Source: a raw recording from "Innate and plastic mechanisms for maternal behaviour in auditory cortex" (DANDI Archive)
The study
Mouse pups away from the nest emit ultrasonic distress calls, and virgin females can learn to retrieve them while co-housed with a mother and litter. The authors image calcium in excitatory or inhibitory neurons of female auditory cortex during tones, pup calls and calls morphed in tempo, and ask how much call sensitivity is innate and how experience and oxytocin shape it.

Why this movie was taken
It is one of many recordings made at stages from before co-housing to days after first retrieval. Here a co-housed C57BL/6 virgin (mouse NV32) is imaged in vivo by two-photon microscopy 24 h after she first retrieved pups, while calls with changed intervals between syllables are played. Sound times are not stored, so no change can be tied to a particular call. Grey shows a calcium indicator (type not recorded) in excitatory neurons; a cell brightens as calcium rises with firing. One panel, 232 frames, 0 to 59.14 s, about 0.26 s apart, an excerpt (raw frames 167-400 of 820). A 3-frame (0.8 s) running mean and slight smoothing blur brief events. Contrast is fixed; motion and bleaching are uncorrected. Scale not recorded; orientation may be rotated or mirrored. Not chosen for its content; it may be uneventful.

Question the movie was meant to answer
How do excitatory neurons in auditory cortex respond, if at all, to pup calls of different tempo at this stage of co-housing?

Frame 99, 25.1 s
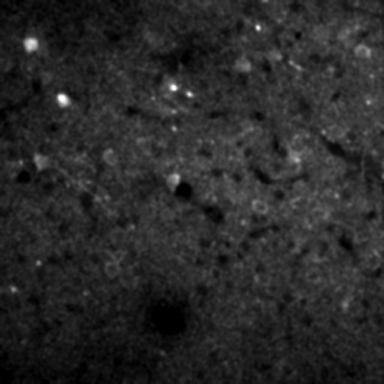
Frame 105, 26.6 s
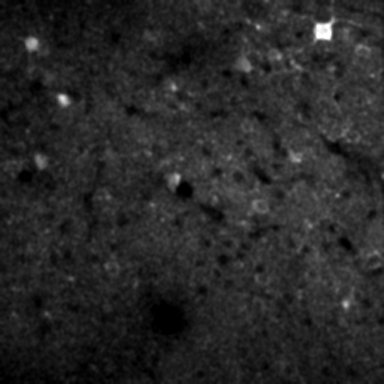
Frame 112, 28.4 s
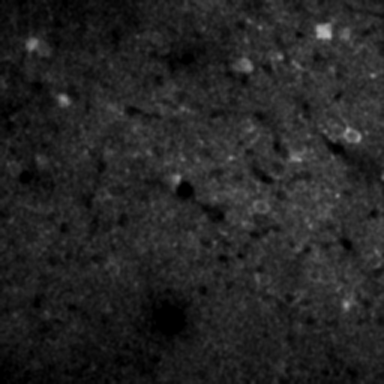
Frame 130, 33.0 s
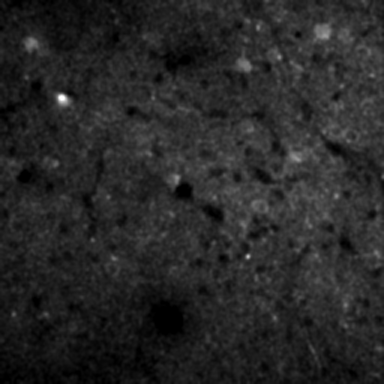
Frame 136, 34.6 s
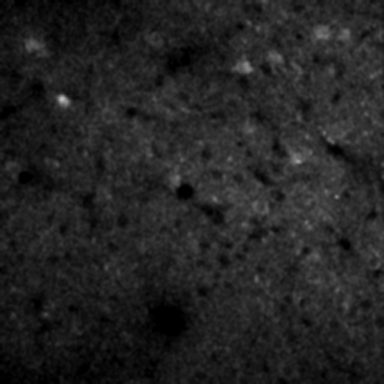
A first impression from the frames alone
An ordered series of events seems to repeat about 20 to 21 s later. Seen: the formerly brightest neuron saturates at about 32.5 s, the small soma near the hole peaks at 33.3-33.5 s, the blocky neuron rises near 35.3 s and the field-edge neuron just after it. The same order returns: brightest neuron saturated from 52.5 s, the same small soma at 54.0 s, blocky neuron from 55.3 s, field-edge neuron from 56.1 s. Offsets are about 20 to 21 s. Earlier, a cluster spot and the brightest neuron flare near 25.2 s and again, apparently at the same place, at 45.6 s, a similar offset. Inference: a repeating stimulus block, an internal recurring sequence or chance among a few often-active cells. Against a strict period: the blocky burst at 26.4 s, the pale soma's event at 37.1 s and the ring cell's event at 28.4 s have no clear match 20 s later, and the broad event near 20 s has none near 40.5 s. The pattern was noticed after the fact.

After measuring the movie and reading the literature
Cells flared twice in similar order; chance possible
In a mouse's hearing cortex four nerve cells lit up in much the same order twice about 21 seconds apart, but once every possible delay is allowed such a repeat is no more than random reshuffling gives, and the four did not repeat it in another recording of the same cells.

What cannot be tested comes first: sound times are not stored and only 232 of 820 frames are available, so the cause of this pattern is untested.

Two-photon movies of auditory cortex show a few excitatory neurons that burst for seconds and many spots, probably neurites, that flash briefly. The first reader saw four somata fire in order, twice, about 20-21 s apart. The timing holds for 4 of 4: half-rise onsets are 31.6/52.2 s (brightest), 32.8/53.6 s (small soma), 35.5/55.7 s (blocky) and 35.6/56.6 s (edge). In the first pass the last two lie within one frame, so their order is unresolved. Motion is small and no frames repeat. The 0.8 s averaging blurs fine order but cannot make a 20 s offset.

Is it more than chance? Among 151 separate spots, a ~20 s lag is mildly favoured if fixed in advance (P 0.05/0.015), but it was noticed afterwards. Allowing any lag it is ordinary (P 0.29/0.38; spot counts 0.32/0.69). Random trains with the four cells' event counts share some lag in 23% of draws; restricted to large bursts, 1%, a choice made after seeing the match. The population trace has no 20.5 s peak. Planted four-spot repeats were usually missed, so these tests bound the effect without excluding it.

In another movie of the same cells that day the full chain appears in 0 of 4 edge-neuron events, though its bright-blocky-edge part appears once; at 48 h the three-cell chain appears in 0 of 8.

Evidence against my reading: with the lag fixed by the main movie, the four other call movies together show a weak excess (combined P 0.017-0.086), which vanishes without NV54 at 6 days (P 0.15-0.69). The same-day movie also passes one fixed-lag test (P 0.02/0.033) and fails the other. A stimulus block therefore keeps about 29%; file lengths fit multiples of 40 frames, so 20.5 s could be two trials (inference). My cadence test was negative but would usually miss a 10 s rhythm.

By sequence score a stronger repeat lies elsewhere: seven spots flash together near 7.3 and 20.0 s, as shared input would give (inference).

The record mentions no such sequence and the paper was not readable. The nearest opened work, entorhinal slow sequences, involves nearly all cells for minutes and was not found in visual cortex; one repeat in four cells adds nothing established. Chance is the best account at about 67%. The full recording with its sound schedule would settle it.

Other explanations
1. Repeating stimulus block or a returning call morph, about 29%. For: sounds were being played (record); the weak fixed-lag excess in the call movies, absent in the tone movie (P 0.90-0.99, but only 71 onsets); file lengths 820, 1220 and 2020 frames are each 20 plus a multiple of 40 frames (10.24 s), so 20.5 s could be two trials (arithmetic inference, not a known schedule). Against: no 10.2 or 20.5 s peak in main-movie population onsets; the excess leans on one movie; most strong bursts do not recur. The cadence test found nothing but is weak evidence: it covers only 3.5-14 s and detected a planted 10.24 s rhythm in just 10-40% of runs.

2. Internal recurring sequence, about 3%. For: one repeat with similar order. Against: no third cycle; full chain absent in the same cells later that day.

3. Artefact, about 1%. The 3-frame mean blurs order within 0.8 s but cannot create an offset of 20 s. The excerpt (232 of 820 frames) allows only one such repeat to be seen, which favours chance matches. Clipping hides peaks, and could hide further rises of a saturated cell. Motion under about 4 px and no repeated frames argue against drift or splicing.

Side result: by sequence score the strongest repeat in the main movie is at 12.3-12.8 s (0.759, any-lag P 0.002/0.01). Nine spots repeat at about that lag, seven of them near 7.3 and 20.0 s together. Shared input would do this (inference); its cause is untested.

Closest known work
Nearest, PMC10781645 (opened): ultraslow oscillatory sequences in mouse medial entorhinal cortex, nearly all cells, continuing for minutes; searched for in visual cortex and not found, although single cells there were slowly periodic. Same: ordered cell activity over tens of seconds. Differs: here one repeat in a few cells of auditory cortex with sounds on. Left as new: nothing established.

PMC2599887 (opened): whether repeated cortical patterns exceed surrogates depends on the surrogate and detector, as here. Differs: intracellular, millisecond scale.

PMC6737089 (opened): ensembles of variable size in mouse A1 with and without tones, 4-6 s intervals. Same: irregular shared population events.

PMC11538960 (opened): two-photon auditory cortex, syllables at 5 s intervals in random order, 10 repeats; cites Schiavo et al. 2020 for its responsiveness test, without this dataset's timing.

PMC8376248 (abstract in search only): ensembles in mouse visual cortex, spontaneous and evoked, lasting weeks.

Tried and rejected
Independent circular shifts leave each cell's own autocorrelation almost unchanged, so the test the first reader proposed cannot by itself judge a shared lag. I used them for the cross-cell sequence score and window counts, and added a null that redraws onsets from pooled population times.

Within-spot interval counts at 20.5 s: main 10 against 7.2 expected; NV32 48 h 17 against 8.6 (pooled P 0.041 at the fixed lag, but best lag 11.8 s, pooled P 0.077 over lags); NV54 6 days pooled P 0.025 at the fixed lag, 0.166 over lags. The NV54 6-day sequence score peaks at 20.99 s, any-lag P 0.017/0.045, but its window count at any lag is ordinary, P 0.20/0.33.

Stimulus cadence: none significant in six movies, with poor power at 10.24 s.

Automatic registration of the field to the 48 h movie failed; those traces in a check are on background. I relocated the cells by eye, and the soma near the hole there is not certain. Many tests were run without a correction across tests, so single P values near 0.02-0.05 mean little.

